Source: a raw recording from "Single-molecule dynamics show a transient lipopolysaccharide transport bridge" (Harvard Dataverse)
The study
The authors image bacteria (inferred to be live Escherichia coli) with one dye-labelled subunit, LptA, B, C, D or E, of the machine that carries LPS from the inner to the outer membrane. Conditions include arabinose induction of LptC variants and LpxC inhibition, with controls.

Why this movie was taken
It is one of many tracking recordings across an arabinose series labelled 0, 1, 5, 15 and 30 (concentrations unknown). Cells carry inducible LptC(G153R), a mutant with disrupted binding to LptA; here the dose label is 30. Grey is labelled LptC, an inner-membrane-anchored subunit (tag and dye unknown). TIRF lights only the cell side next to the coverslip; cell outlines are not shown. 150 frames, 0.10 s apart, 0 to 15.2 s, are the start of a 51 s recording; no stimulus is recorded. The 30.7 µm spot-rich crop (0.080 µm per pixel) is smoothed and background-subtracted, with fixed contrast and no bleach or drift correction. Spots can vanish by bleaching, blinking or leaving the lit zone; some may be dye on the glass. Brightness and spot counts are not comparable between movies.

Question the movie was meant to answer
How do labelled LptC molecules move when LptC(G153R) is induced, compared with other doses and the uninduced control?

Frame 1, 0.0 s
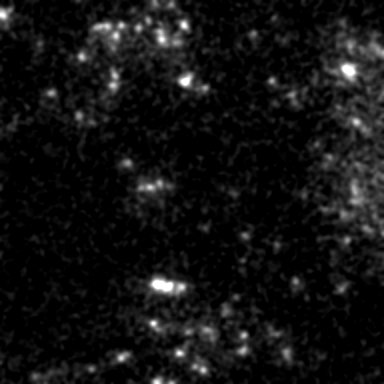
LptC belongs to the machine that moves LPS from the inner membrane to the cell surface. In other work, the ATPase LptB, paired with LptF and LptG, extracts LPS from the inner membrane and passes it to LptC, whose single transmembrane helix anchors a periplasmic domain. LptA then joins LptC to LptD/LptE in the outer membrane, forming a protein bridge along which LPS slides. A bridged LptC should be held nearly still by the slow outer membrane, whereas an unbridged one should diffuse more freely in the inner membrane. LptC(G153R) binds LptA poorly, so inducing it could fill LptB2FG complexes with a bridge-deficient partner and displace labelled LptC; whether the label is on the mutant or on another copy is not stated.

At the start, labelled LptC appears as separate, diffraction-limited spots, consistent with one or a few molecules each. Two short rows, each about 3 µm long, have the size of a rod-shaped cell carrying several molecules, one much brighter and probably holding overlapping copies. The weaker haze along one side may be fast-moving or out-of-focus LptC, or background. A single frame cannot separate bridged from free molecules; whether spots hold position over the next frames will begin to.

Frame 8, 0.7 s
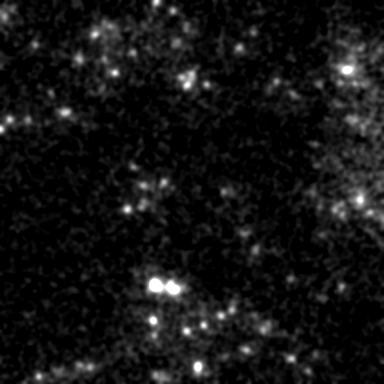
LptC shows two behaviours over this 0.7 s: some molecules hold position while others shift or come and go, as expected if slow and mobile pools coexist. In the brightest cluster, one end stays put while the signal beside it merges and separates between frames, ending as two lobes about 1.4 µm apart. Several labelled LptC molecules probably diffuse in the inner membrane there, though blinking among overlapping copies could look similar.

The bright spot near the hazy side barely moves, consistent with bridge-bound LptC but equally with dye on the glass. In the central group, LptC appears about 2 µm to one side of the original row from 0.4 s. That is wider than a typical rod, so these molecules probably belong to a second cell lying alongside the first, not to the same membrane.

Inner-membrane proteins in other work diffuse a few tenths of a micrometre per 0.1 s, so crowded spots cannot be linked confidently. Mobile LptC would fit G153R-weakened bridging, but this interval alone cannot attribute it to the mutant.

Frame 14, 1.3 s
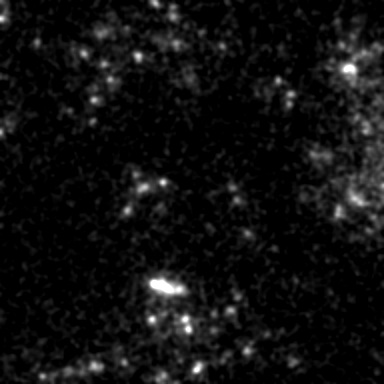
A slow pool of LptC now stands out more clearly. The spot just below the brightest cluster and one spot in the central group stay within about 0.1 µm of their starting positions for 0.6 s, while two or three dimmer central spots wander 0.3-0.4 µm. By my estimate, an LptC diffusing freely in the inner membrane would probably wander about half a micrometre in that time, so only the first two are clearly slow. Bridged LptC would behave this way, so some labelled copies may still engage LptA at this dose, but dye on the glass would look the same, and in other work some membrane proteins are static even in bacteria without an outer membrane (PMC6120080).

Other LptC signals remain changeable. Within the bright cluster the two lobes merge by 0.8 s, and the far side is weaker at 1.3 s while the opposite end stays put, consistent with movement, bleaching or blinking. Below it, a pair of spots about 0.9 µm apart seems to step along its own axis between 1.1 and 1.2 s. One spot actually stays put while its neighbour on one side dims and another brightens on the other side, so no molecule need have moved. To one side of the cluster, a spot fades and brightens again in place, which favours blinking over travel there.

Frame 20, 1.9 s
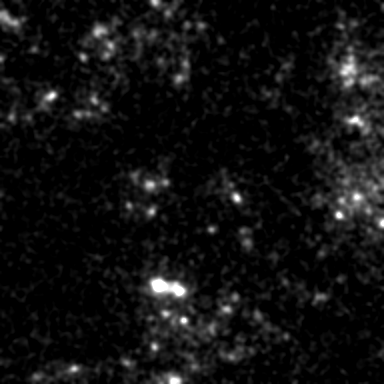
Individual LptC molecules now show how briefly the slow pool can be followed. Below the brightest cluster, one LptC spot stays within about 0.2 µm through 1.9 s, as a bridged complex would, though stuck dye remains possible. Its neighbour holds until 1.7 s and then disappears. A steady spot in the upper group persists through 1.8 s and is gone a frame later, favouring bleaching, blinking or a sudden escape over slow diffusion. Such losses do not report bridge release.

In the cluster, one end stays fixed while the remaining LptC resolves into three peaks, becomes two lobes, dims and recovers, all along the same axis. Recovery rules out permanent bleaching as the only cause; diffusion within one cell's inner membrane is likely, with blinking still possible. A central spot appearing at 1.5 s shifts roughly 0.6 µm in 0.4 s, possibly an unbridged molecule.

The bright spot near the haze, earlier steady, now weakens and breaks up, so it probably held several copies.

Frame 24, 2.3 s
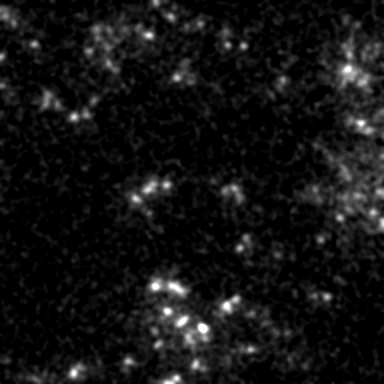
Slow and changeable LptC still lie within a micrometre or two of each other. Below the brightest cluster, two spots about 1.4 µm apart each stay within roughly 0.2 µm from 1.9 to 2.3 s, and a second pair to their side also largely holds position. Coupling to the outer membrane through LptA would hold LptC like this, but so would attachment to the glass.

Beside the steady spots, LptC appears at 2.1 s and again, separately, at 2.2 s. The second spot is bright by 2.3 s and shifts about 0.3 µm. These could be inner-membrane molecules diffusing into the lit side or recovering from blinks. In the central group, one dim spot seems to shift about 0.7 µm, a candidate for unbridged LptC.

The cluster's fixed end dims markedly by 2.3 s, so it probably holds several copies and is not the single anchored complex its steadiness could suggest. Its inner lobes keep rearranging along the same axis. None of this yet separates a mutant effect from ordinary LptC exchange.

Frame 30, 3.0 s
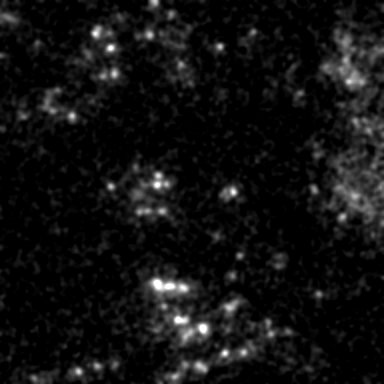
Some LptC molecules now look slowed right after a moving phase. The spot beside the brightest cluster, which shifted about 0.3 µm as it brightened by 2.3 s, then stays within about 0.2 µm through 3.0 s. A diffusing LptC joining an LptA bridge could do this, but so could dye landing on the glass.

One steady spot I described earlier was probably not a single complex: it gives way by 2.4 s to two dimmer spots about 0.8 µm apart, and by 2.9 s a bright, elongated signal lies between them, suggesting two LptC copies separating and meeting. Its neighbour holds position until 2.9 s and is faint at 3.0 s.

In the cluster, the dimmed fixed end recovers while the inner lobes brighten, then separate into peaks by 3.0 s, which fits molecules exchanging along one membrane or blinking. In the central group, LptC holds one edge while dimmer copies keep rearranging about 2 µm away. Slow and mobile pools still coexist; the mutant's contribution remains unresolved.

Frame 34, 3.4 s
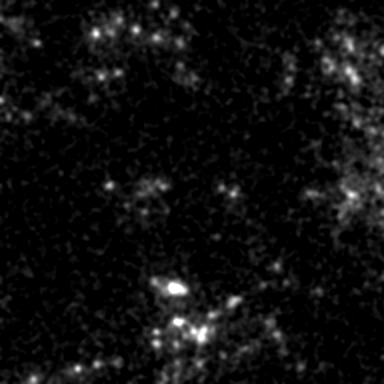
LptC in the brightest cluster redistributes along the membrane: three peaks at 3.0 s blur and dim by 3.2 s, then a compact bright spot forms by 3.4 s about 1.4 µm from the end I had called fixed. That end is now faint, so no copy there stays continuously visible, though an anchored copy in a dark state would look the same. A neighbouring spot stays sharp at 3.2 s, arguing against overall focus loss; molecules diffusing during the exposure and then overlapping, or blinking, are likelier.

That sharp LptC spot holds within about 0.1 µm until 3.2 s, weakens, and by 3.4 s the brightest signal lies roughly 0.6 µm away. A slowed molecule could have broken free, but nearby copies brighten at the same time, so identity could have switched.

In the central group, the LptC at the previously steady edge persists through 3.3 s, then dims by about half at 3.4 s without moving, while an isolated spot beside the group remains. This does not distinguish unbridging from bleaching or blinking, nor reveal G153R's contribution.

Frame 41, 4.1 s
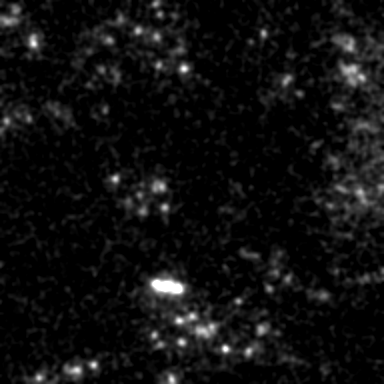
LptC signal returns to the brightest cluster's outer end at nearly the same place, within about 0.2 µm, after almost vanishing by 3.3-3.4 s. It sharpens by 3.6 s, strengthens by 3.9 s and joins the inner signal by 4.1 s. An immobile LptC recovering from a blink would do this, as would mobile molecules repeatedly reaching one boundary of a cell's membrane. Because the whole row brightens, copies probably also entered the lit zone or recovered from dark states.

Below it, two partly overlapping LptC signals about 0.8 µm apart each hold within about 0.3 µm from 3.6 to 4.0 s, then weaken and spread. Beside the central group, one LptC spot drifts about 0.5 µm between 3.5 and 3.9 s through intermediate positions, then holds through 4.1 s. Permanently stuck dye would not drift like that, and the intermediate positions favour one moving molecule over replacement by another; whether it then paused on an LptA bridge or merely reached a membrane boundary cannot be told. Dose dependence remains unresolved.

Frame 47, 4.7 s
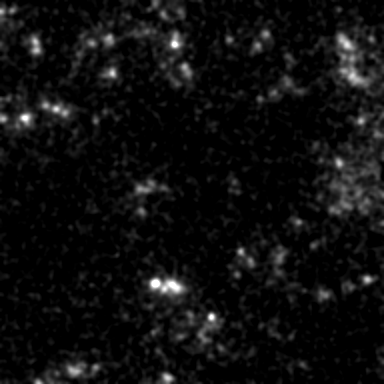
LptC at the outer end of the brightest cluster behaves more like a slow or confined pool, while its neighbours keep rearranging. The outer end stays within about 0.2 µm through 4.7 s. The inner signal blends with it until 4.4 s, separates by 4.5 s, and then dims and breaks into unequal peaks. The inner loss could be diffusion out of the lit zone, blinking or bleaching; the outer end could be bridged LptC, molecules trapped near a cell end, or stuck dye.

Below it, two LptC spots emerge by 4.5 s about 1.7 µm apart and barely move. One is lost by 4.7 s while the other remains, so dwell ends molecule by molecule, although bleaching or blinking would end it too. Two other steady spots fade by 4.5 s without an obvious step.

In the central group, most LptC signal fades by 4.4 s, and the molecule that held after its 0.5 µm drift is lost. The cluster stays bright then, arguing against overall focus loss. These short tracks cannot assign slowing or loss to G153R.

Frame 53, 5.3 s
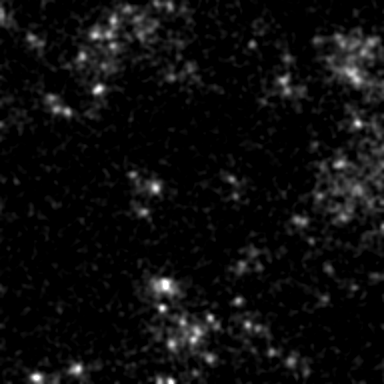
LptC in the brightest cluster loses its steady outer end and dims to an overlapping pool. At 4.7 s three peaks span about 1.5 µm; at 4.8 s only two, 1.1 µm apart, are resolved, but three again span about 1.5 µm at 4.9 s, so this LptC did not simply draw together. The outer end then fades, the whole row falls to about half its 4.7 s signal by 5.2 s, and a compact signal returns at 5.3 s. A central-group spot is bright at 5.2 s, so overall focus loss is unlikely. Blinking, bleaching or departure of several copies fits the dimming, with mobile copies probably redistributing as well; the outer end's long dwell is compatible with confinement and does not require a bridge.

Below, one LptC spot holds within about 0.15 µm from 4.7 to 5.3 s while dimming. About 3.6 µm away, another, present from 4.9 s, creeps only 0.3-0.4 µm by 5.3 s, and dimmer copies appear between them. Permanently stuck dye fits the first better than the creeping one. Slow, possibly bridged LptC therefore persists at this dose, but G153R's contribution is still unresolved.

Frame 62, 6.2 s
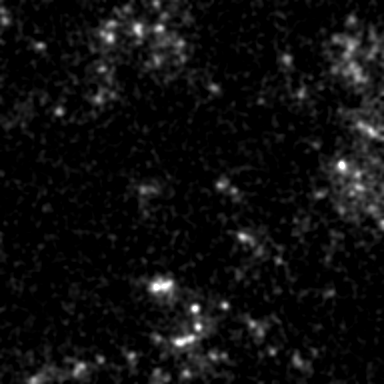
LptC in the brightest cluster spreads out again, so the compact state at 5.3 s was transient. At 5.5 s a second spot lies about 1.2 µm from the main one; the signal then forms a row about 2.6 µm long from 5.6 to 5.9 s, and shrinks to two lobes about 0.7-0.8 µm apart by 6.1-6.2 s. Repeated spreading and gathering along one axis fits several mobile copies confined in one cell's inner membrane, with blinking among them an alternative.

Just below, one LptC spot stays within about 0.3 µm from 5.5 to 6.2 s while its neighbours change, as a bridged molecule would. In the haze, another wanders up to about 0.35 µm and brightens in place, which suggests added copies or dye recovery, not a change in binding.

The central group nearly vanishes by 5.9 s while the cluster stays bright, again arguing against overall focus loss. Slow and changeable LptC still coexist at this dose; G153R's contribution remains unresolved.

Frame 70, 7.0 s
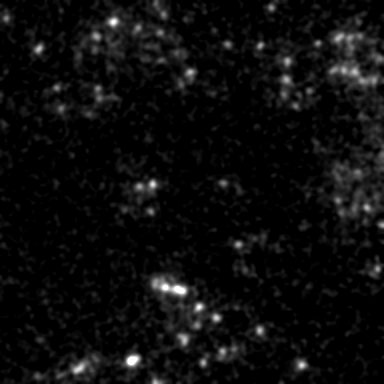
LptC in the brightest cluster keeps rearranging along one axis. Two lobes 1 µm apart separate to about 1.7 µm by 6.5 s, one end dominates as the other fades at 6.6 s, and three peaks span about 1.9-2.2 µm by 6.9-7.0 s. Mobile copies sharing one cell's inner membrane probably cause this, though blinking could also shift the balance.

Below it, two LptC spots about 1.5 µm apart each stay within roughly 0.3 µm through 7.0 s, as bridged molecules would, although one dims. The steady spot in the haze holds within about 0.2 µm until 6.6 s, dimming, and is lost by 6.7 s without a visible step, favouring bleaching or blinking over release. Beside the haze, another LptC fades by 6.7 s and recovers at the same place by 6.9 s, so it probably blinked; new signals next to it resolve into a row. LptC also reappears in the central group. G153R's contribution remains unresolved.

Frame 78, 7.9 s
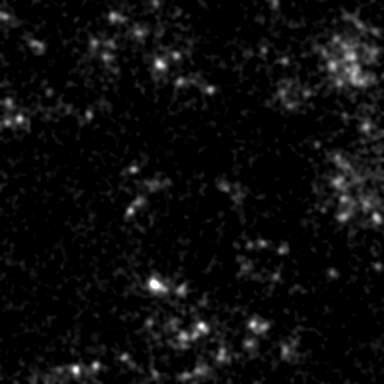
LptC in the brightest cluster shifts its balance from one end of the row to the other. The end that dominated through 7.1 s fades by 7.3 s, while the opposite end brightens and stays within about 0.3 µm through 7.9 s. Roughly 2.1 µm away, a dim spot is missing at 7.8 s and back at nearly the same place at 7.9 s. Mobile copies may be gathering in one part of the membrane, but unequal blinking among slow or stuck copies fits equally well.

Just below, two steady LptC spots about 1.6 µm apart end separately: one nearly disappears at 7.4 s, while the other holds within 0.15 µm until 7.5 s and is gone by 7.8 s. Farther away, a very bright signal made of two overlapping LptC spots loses one copy by 7.2 s, and the other fades over the next 0.2 s where it stands, favouring bleaching or blinking over unbridging. To the side, another LptC signal holds until 7.3 s, dims, then creeps and splits into two lobes, suggesting slow motion or a second copy. G153R's contribution remains unresolved.

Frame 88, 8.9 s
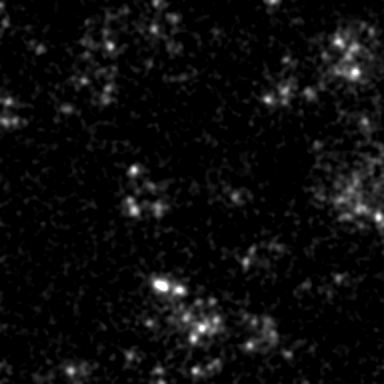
LptC in the brightest cluster draws together slowly. The dominant end drifts about 0.5 µm along the row and elongates, probably because it holds overlapping copies. Its partner, about 2.1 µm away at 7.9 s, blurs and nearly vanishes by 8.4 s, then returns bright at 8.6 s and lies about 1.5 µm away by 8.9 s. The drift suggests that not all of this LptC is stuck dye, whereas the partner's return could be recovery from a blink or arrival of another molecule.

Just below, one LptC signal holds within about 0.3 µm for the whole second, one of the longer dwells so far, as a bridged complex would. A companion clear by 8.4 s creeps only 0.3-0.4 µm, while a third brightens at 8.1 s and dims by 8.6 s in place, favouring blinking or brief overlap over release.

By contrast, LptC farther along forms a row about 3.7 µm long at 8.7 s that has largely broken up by 8.9 s, probably mobile copies in one membrane. Slow and mobile pools still coexist; G153R's contribution remains unresolved.

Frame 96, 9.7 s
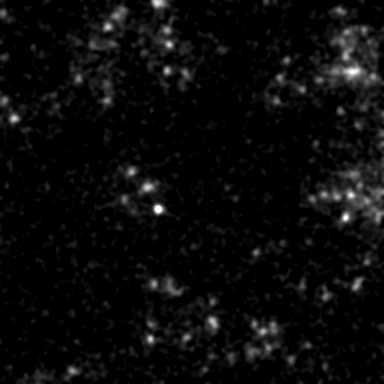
LptC in the brightest cluster merges, spreads and then loses most of its signal. Its two lobes join into a short bar by 9.2 s, separate again at 9.3 s into ends about 1.4 µm apart, and become three dimmer peaks at 9.4 s. Only a faint spot and arc remain at 9.7 s. A central LptC stays sharp and bright, arguing against overall focus loss. The early rearrangement fits mobile, overlapping copies; the stepwise dimming more likely reflects bleaching, blinking or departure from the lit zone.

In the central group, three LptC spots hold within about 0.3 µm from 9.2 to 9.7 s, as bridged complexes or stuck dye would. One brightens by 9.2 s as a neighbour about 1.9 µm away fades; it was already dimly present, so recovery or an added copy is likelier than one long jump.

Below the cluster, one LptC spot holds within about 0.35 µm from 9.2 to 9.6 s while a second, 0.6-0.8 µm away, is resolved beside it at 9.4 and 9.6 s; by 9.7 s the first has faded and the remaining signal lies on the second's side. The brightness passes between neighbouring copies, so the apparent 0.6 µm shift needs no single molecule to travel. G153R's contribution remains unresolved.

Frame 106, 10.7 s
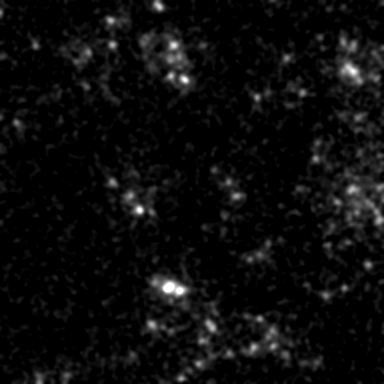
LptC in the brightest cluster recovers from near-loss: two lobes about 1 µm apart return by 9.9 s, become a short bright bar at 10.0 s, a compact signal by 10.4 s, and two bright overlapping spots again by 10.7 s. Bleaching therefore cannot explain most of the dimming at 9.7 s; blinking, out-and-back movement through the lit zone, or arrival of other copies could.

In the central group, the sharp LptC spot that had been holding lies about 0.5 µm away by 9.9 s, dimmer, has nearly vanished at 10.0 s, and is dimly back near there at 10.1 s. If it is one molecule, it was not stuck dye, and it blinked instead of leaving. Another shifts back and forth, staying within about 0.3 µm of one position from 10.1 to 10.7 s, which fits loose confinement and shows no clear release.

Below the cluster, an LptC spot appears abruptly at 10.0 s and stays within about 0.3 µm to 10.3 s; two peaks are then resolved at 10.5-10.6 s, and only the farther one remains by 10.7 s. Neighbouring copies exchanging brightness explain this without one molecule creeping. G153R's contribution remains unresolved.

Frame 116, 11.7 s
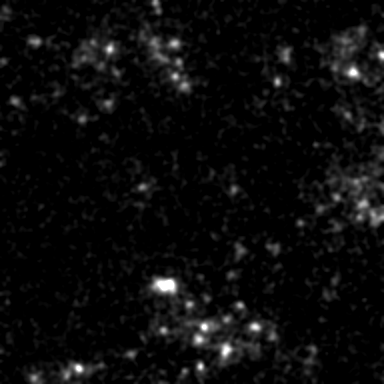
LptC in the brightest cluster stays gathered for most of this second. Its two lobes merge by 10.9 s, and the signal remains a compact, changing bar through 11.7 s, its bright centre wandering up to about 0.7 µm. Several overlapping copies probably share this membrane region; crowding alone does not show bridge binding.

In the central group, the wandering LptC spot remains within about 0.3 µm of the same position through 11.4 s, so it behaves as a confined molecule that never escapes while visible. Between 11.4 and 11.5 s it is lost together with the other bright spots of its group, which lie in neighbouring cells, while the cluster stays bright. Independent unbridging or bleaching would rarely coincide like this; these cells shifting in the lit zone, or a chance run of blinks, is likelier.

Below the cluster, two LptC signals about 1.2 µm apart persist, one moving within 0.5 µm, while the other lengthens and separates from 11.2 s into two peaks 0.4-0.7 µm apart, so it holds at least two copies. Near the haze, another holds within 0.15 µm from 10.9 s, like bridged LptC or stuck dye. A slow pool persists; G153R's contribution remains unresolved.

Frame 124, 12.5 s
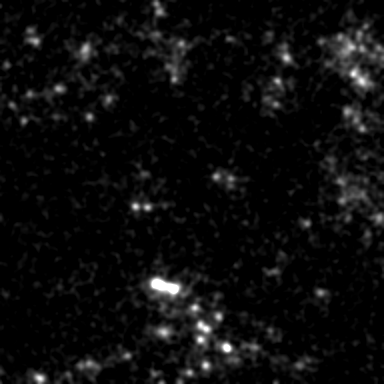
LptC in the brightest cluster stops being a single compact pool and spreads along its row again. The bar splits into ends about 1 µm apart at 12.0 s and nearly 2 µm at 12.2 s while dimming, then closes to about 1.1 µm and brightens by 12.5 s. The dominant end also drifts about 0.6 µm outward. Several mobile copies sharing one membrane probably explain this, with blinking contributing.

Just below it, an isolated LptC spot that had barely moved until 11.9 s drifts about 0.5 µm by 12.5 s in small, mostly one-way steps and stays bright, so it is neither stuck dye nor an obvious swap. Slow diffusion, or brief pauses between moves, would look like this. Farther below, one LptC spot stays within roughly 0.15 µm throughout, as a bridged complex or stuck dye would. The two-copy signal there shows peaks about 0.6 µm apart at 12.5 s, and its neighbour nearly vanishes at 12.2 s and returns in place, favouring a blink.

About 6 µm from the cluster, two LptC spots draw from 1.6 µm apart at 12.1 s to 0.9 µm by 12.4 s, then keep that spacing: possibly slowing, but too brief to indicate bridge capture. G153R's contribution remains unresolved.

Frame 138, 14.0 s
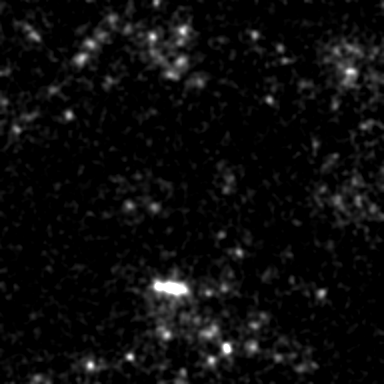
LptC in the brightest cluster keeps one end of its row occupied while the other end changes more. The outer end stays within about 0.5 µm, whereas the inner signal fades at 12.8 s, returns 1.5 µm away and brighter at 13.1 s, fragments by 13.5 s and recovers by 13.8-14.0 s. A confined or slow pool beside mobile copies would do this, as would unequal blinking.

Below it, one bright LptC signal holds within about 0.3 µm for all 1.5 s, dimming and recovering, as a bridged complex or stuck dye would. It briefly resolves into two peaks about 0.6 µm apart at 13.7 s, so a second copy probably lies or passes there.

The pair about 6 µm from the cluster did not settle: one spot remains at 12.8 s, none is clear at 13.1 s while the cluster stays bright, and two dim spots lie about 2 µm apart by 14.0 s. This weakens the hint of slowing there, favouring mobile or blinking copies.

Elsewhere, LptC resolves into a row about 4 µm long by 13.8 s, probably several copies along one cell. G153R's contribution remains unresolved.

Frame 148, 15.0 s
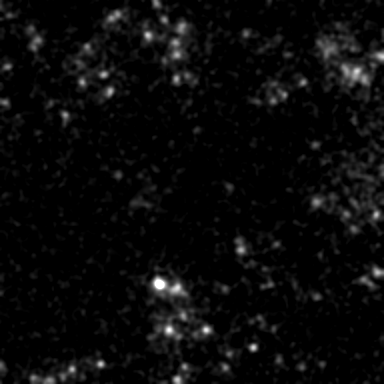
LptC in the brightest cluster shifts its balance toward the outer end. Two lobes 1.0-1.3 µm apart stay fairly even until 14.7 s, then the outer one dominates and the inner dims by 15.0 s. The outer end wanders up to about 0.5 µm, so it is probably several loosely confined copies, not one bridged molecule.

Below it, the bright LptC spot that had held for 1.5 s stays within about 0.2 µm until 14.5 s, when it dims and elongates, and is gone by 14.7 s. A neighbour holds within 0.1 µm for the whole second and recovers after dimming at 14.8 s, so a blinking bridged complex or stuck dye fits, not release.

About 6 µm from the cluster, paired LptC spots again approach, from 2.0 µm apart to 1.2 µm by 14.5 s, because one moves while the other stays nearly still. Both have faded by 14.8 s. Slow and mobile LptC thus coexist throughout; without other doses, G153R's contribution remains unresolved.

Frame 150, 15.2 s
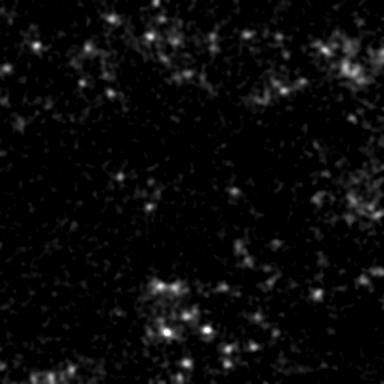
LptC's shift toward the outer end of the brightest cluster was transient. The two lobes, about 1.4 µm apart at 15.0 s, become similarly bright at 15.1 s about 1.1 µm apart, then both dim at nearly that spacing by 15.2 s. Nearby LptC stays bright, so overall focus loss is unlikely; mobile overlapping copies, blinking or bleaching could each cause this.

Below, two LptC spots about 3 µm apart persist, one within 0.1 µm and the other within about 0.3 µm, as bridged complexes would, or stuck dye. Between the cluster and the haze, a dim LptC spot brightens in place, which suggests dye recovery or an added copy. Elsewhere, an overlapping pair stretches into a faint line, then two dim spots about 1.4 µm apart, probably mobile copies.

Slow and mobile LptC coexist to the end of this segment. Only if the slow spots are bridged, and not confined in some other way or stuck, does this mean that induction at this dose has left some labelled molecules engaged. Whether it shifted their balance requires the other doses and the uninduced control.

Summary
LptC is anchored in the inner membrane, where, in other work, it receives LPS from LptB2FG and passes it to LptA, part of the bridge to LptD/LptE in the outer membrane. A bridged LptC should be nearly still, an unbridged one more mobile. Stillness does not prove bridging: in other work, the inner-membrane protein TonB is confined to a radius of about 0.27 µm (PMC5147803), and some membrane proteins of Bacillus, which has no outer membrane, have a static fraction (PMC6120080).

Over 15.2 s, labelled LptC behaved as a mixture. Some signals held within 0.1-0.3 µm for half a second to over three seconds (0.7-1.3, 5.5-6.2, 11.1-14.5 s), as bridged complexes or stuck dye would; the longest briefly resolved into two peaks. Others drifted about 0.5 µm (3.5-3.9, 11.9-12.5 s), or appeared and disappeared too fast to link. In the brightest cluster, the signal repeatedly spread and gathered along one axis (three peaks at 6.9-7.0 s, nearly lost at 9.7 s, back by 10.7 s, two lobes at 15.2 s). Mobile copies confined in one cell probably explain this, with blinking contributing. The whole-field signal fell by almost half, so bleaching probably contributes too. Neither pool visibly replaced the other.

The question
Partly. At dose label 30, LptC motion is heterogeneous: slow spots persist (11.1-14.5 s; two near the cluster at 15.0-15.2 s), while other signals drift or rearrange (3.5-3.9, 11.9-12.5 s). Induction therefore did not visibly free every labelled molecule, provided some slow spots are bridged LptC and not otherwise confined or dye on glass. Crowding, blinking and bleaching prevent reliable tracks by eye, so I cannot give diffusion coefficients or pool sizes. The comparison is not answered. Dwells of 2 s or more also occur in two uninduced recordings and in one at label 5, so they are not peculiar to this dose, but their numbers cannot be compared between movies. Whether the label is on G153R is not stated. This movie neither supports nor excludes a dose effect.

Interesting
1. LptC beside the central group drifts about 0.5 µm and then holds (3.5-3.9 s, then to 4.2 s). This could be a free molecule captured by LptA. Low confidence, because it may simply have reached a membrane boundary. Sparser labelling and faster imaging, with and without LptA depletion, would test it.

2. An isolated LptC spot, almost still until 11.9 s, drifts about 0.5 µm by 12.5 s in small steps. It could be in unbridged LptB2FG or alternating rapidly between states; its net distance alone does not exclude simple slow diffusion. Stage drift is unlikely because other spots stayed put. Low to moderate confidence. Two-colour tracking with LptB or LptF, and multi-state fits including fixed cells, would help.

3. One row stays occupied by bright LptC for nearly the whole segment, while the central group repeatedly almost vanishes (5.9, 11.5 s), at 11.5 s losing its bright spots together within 0.1 s. Cells may carry unequal LptC copy numbers, perhaps from uneven arabinose induction if the label is on the induced copy; better or fluctuating TIRF contact is an alternative, favoured by the joint loss. Low confidence. Cell outlines, whole-cell fluorescence and an arabinose-driven reporter would distinguish these.

